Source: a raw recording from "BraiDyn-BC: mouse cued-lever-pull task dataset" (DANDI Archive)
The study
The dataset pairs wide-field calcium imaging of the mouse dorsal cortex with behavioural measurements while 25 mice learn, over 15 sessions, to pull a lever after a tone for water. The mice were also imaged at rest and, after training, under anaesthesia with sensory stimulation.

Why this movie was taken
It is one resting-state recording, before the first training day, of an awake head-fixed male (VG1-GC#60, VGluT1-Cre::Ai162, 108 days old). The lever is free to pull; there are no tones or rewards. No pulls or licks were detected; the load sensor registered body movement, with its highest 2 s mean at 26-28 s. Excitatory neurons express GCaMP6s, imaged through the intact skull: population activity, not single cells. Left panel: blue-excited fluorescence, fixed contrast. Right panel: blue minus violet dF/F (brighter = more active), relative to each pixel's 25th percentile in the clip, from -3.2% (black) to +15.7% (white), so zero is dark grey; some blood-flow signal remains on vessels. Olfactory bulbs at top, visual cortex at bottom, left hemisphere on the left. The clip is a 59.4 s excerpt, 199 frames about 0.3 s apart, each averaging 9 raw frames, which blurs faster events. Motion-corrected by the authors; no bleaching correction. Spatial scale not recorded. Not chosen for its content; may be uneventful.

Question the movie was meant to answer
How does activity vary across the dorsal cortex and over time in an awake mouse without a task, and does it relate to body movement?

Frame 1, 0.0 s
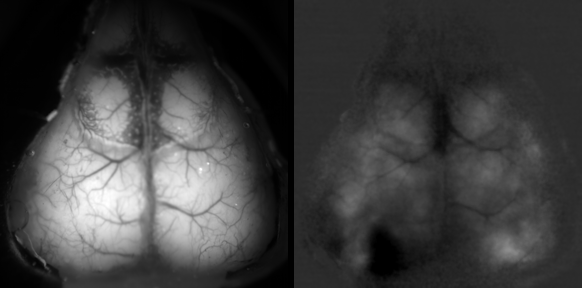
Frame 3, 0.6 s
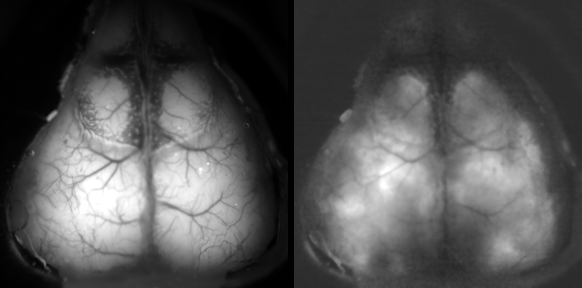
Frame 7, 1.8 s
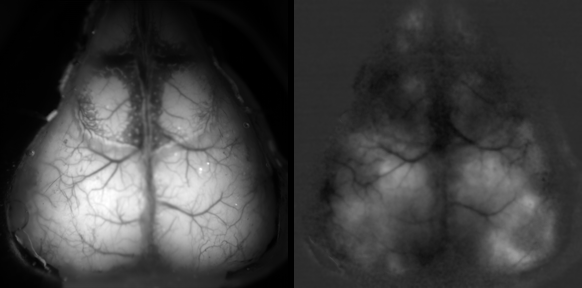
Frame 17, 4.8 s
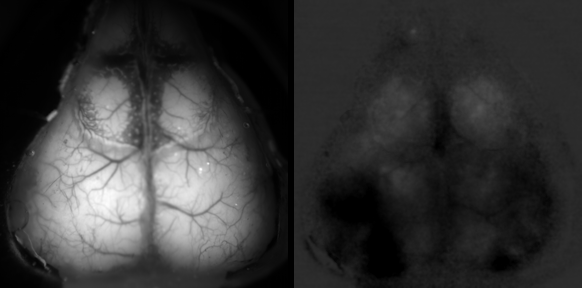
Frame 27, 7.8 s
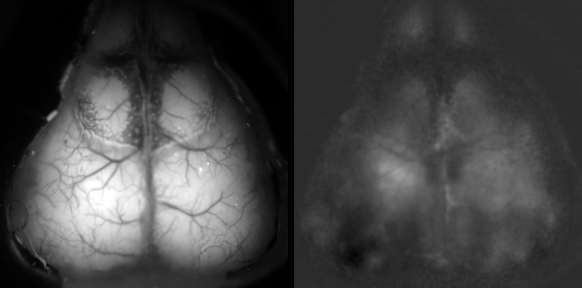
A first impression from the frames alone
Sharply bounded visual-cortex silences in an awake mouse, sometimes in one hemisphere only. Compact posterior territories fall below the display floor at 0.0, 4.8, 14.7-15.0, 45.0, 46.2, 54.6 and 59.4 s. Some are one-sided (left at 0.0 and 14.7 s, right at 55.8 s) and the last is nearly mirror-image. The notes report most or all of the depth before blood correction, edges that ignore vessels, and changes within 0.3-0.9 s. Local silent states are known from drowsy or sleep-deprived animals. In an awake resting mouse they could be local down states, withdrawn thalamic drive, or visual cortex tracking eye closure or gaze. The mechanism is a guess, and the percentile reference makes depth relative, so true silence is not shown.

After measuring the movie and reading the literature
Visual cortex dims on each side separately
In this awake mouse the visual areas of the two hemispheres briefly dim, usually together and a few times on one side only; these look like low points of a signal already known to be less tied between left and right there, and the display cut-off makes them look blacker and sharper than they are.

No eye trace, spiking record or GFP control could be examined, so the cause and any true silence are untested.

The first reader saw black patches in posterior cortex of a resting awake mouse, sometimes on one side, and called them sharply bounded silences. The patches are real at every time listed. In the main clip their depth is present in blue fluorescence alone (blue -1.87%, corrected -1.99%), so blood-flow correction does not create them. They lie where a flash excites cortex in another, anaesthetised mouse, so they are probably in visual cortex.

Silence is not supported. The display turns black 3.2% below a baseline set at each pixel's 25th percentile, and up to 72% of a patch sits on that floor. In blue, dark patches are no sharper than bright ones (gradient ratio 0.053 against 0.060). The visual signal is skewed upward, and in 69% of its lowest frames somatosensory cortex is also low. Against this reading, visual troughs are deeper than somatosensory ones in IQR units in five of five awake movies, and deeper than motor ones in three.

One-sidedness is real but rare. By a strict test it happens in 3 runs in this clip, and in 4 of 5 awake movies overall (8 runs), against none in somatosensory or motor cortex in any movie, and none in visual cortex in the one anaesthetised clip. Left-right correlation is lower in visual than somatosensory cortex in 5 of 5 awake movies, but the interval excludes zero in 4 of 5, from 2 of 3 mice, and a small difference remains under anaesthesia.

Looser coupling is in print: PMC6510533, opened by keyword, found ongoing activity in awake mice largely bilateral except in monocular primary visual cortex. What is left is a description of single one-sided troughs. Eye movements are a leading candidate driver, because saccades modulate mouse visual cortex even with retinal activity blocked (PMC9534749), but nothing here tests this. Local down states are possible and unneeded. A weak undershoot follows brief peaks, equally in somatosensory cortex.

Baseline choice and clipping can produce the black look, not the left-right difference in blue fluorescence. Averaging nine raw frames blurs fast events. The source paper, searched by keyword, does not report this. Its right-eye video would allow the decisive test: align one-sided dips to saccades and blinks across all resting sessions.

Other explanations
1. Eye-movement or gaze-linked modulation of V1, or unequal input from the two eyes. Compatible with the best explanation as its driver; about 35% as a contributor. For: 0.3-2 s events, one- and two-sided. PMC9534749 reports suppression of mouse V1 in the non-preferred saccade direction, and saccade responses that survive TTX in both eyes. Against: no eye trace here, so untested; visible lighting not documented in the passages read.
2. Local down or OFF states, about 8%. For: regional, in stiller periods, V1 troughs deeper than S1 in IQR units. Against: no obvious plateau, positive skew in 9 of 10 awake V1 traces, dips also during the task. Calcium imaging cannot show silence.
3. Undershoot after brief peaks, about 10% as main cause. Post-peak minimum 0.18 IQR below pre-peak minimum, n=59 (p=0.043), but S1 gives -0.19, n=41 (p=0.015).
4. Blood flow or correction, under 5% in the main clip (implied violet +0.12% in dips). In mouse #63 it is not negligible: blue -3.42, corrected -2.05, so I do not extend the exclusion to that mouse.
5. Blink or light change. A common light change would not make the two sides move oppositely; eye closure on one side is untested.

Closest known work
NEAREST, opened by keyword: PMC6510533. Widefield voltage and calcium imaging in awake mice: ongoing activity is largely bilateral but left-right correlation is lower than expected in monocular V1, in all conditions. Same: weaker coupling restricted to visual cortex. Differs: task or passive viewing, blink and saccade trials excluded from the ongoing-activity analysis. Left as new here: only a description of single one-sided troughs (8 strict runs in 5 awake clips), without cause.
PMC9534749 (opened by keyword): saccade-linked V1 excitation and suppression, single units; no mesoscale maps.
PMC10506534 (opened by keyword): 12% of saccade-responsive visual neurons suppressed by all saccades.
PMC5883328 (opened by keyword): arousal depolarises then hyperpolarises V1; voltage signal, tied to running and pupil.
PMC8253780 (not opened, abstract): whisking reduces interhemispheric correlation in barrel cortex.
PMC12632314 (not opened, abstract): optogenetically induced local ON/OFF periods in awake mice.

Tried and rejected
- My first draft said one-sided dips occur in 5 of 5 awake movies. Wrong: under the strict test it is 4 of 5; in the day-9 clip the frames first counted (60, 61) had both sides low.
- Sharp edges: rejected by upward profiles and by gradients in all directions. Neutral frames have the highest gradient/amplitude ratio (0.071), partly because their amplitude is low.
- Special low state: not supported, but V1 troughs are deeper than S1 in IQR units in 5 of 5, which goes against me.
- V1-specific undershoot: equal in S1.
- Anaesthesia as a clean negative: only partly. No one-sided dips, but correlation there is still slightly lower in V1.
- Could display, averaging or excerpting produce it? The percentile baseline and clipping produce the black, hard-edged look and below-zero values, but not the left-right difference, which is present in blue alone. Averaging 9 frames blurs fast events and could merge two. The excerpt is 59.4 s per session, so rates are not estimated. The blue reconstruction is 8-bit.
- V1 ROIs were placed by hand on the main clip's dips and reused at the same pixels elsewhere; the one anaesthetised clip is a different mouse with sensory stimuli.

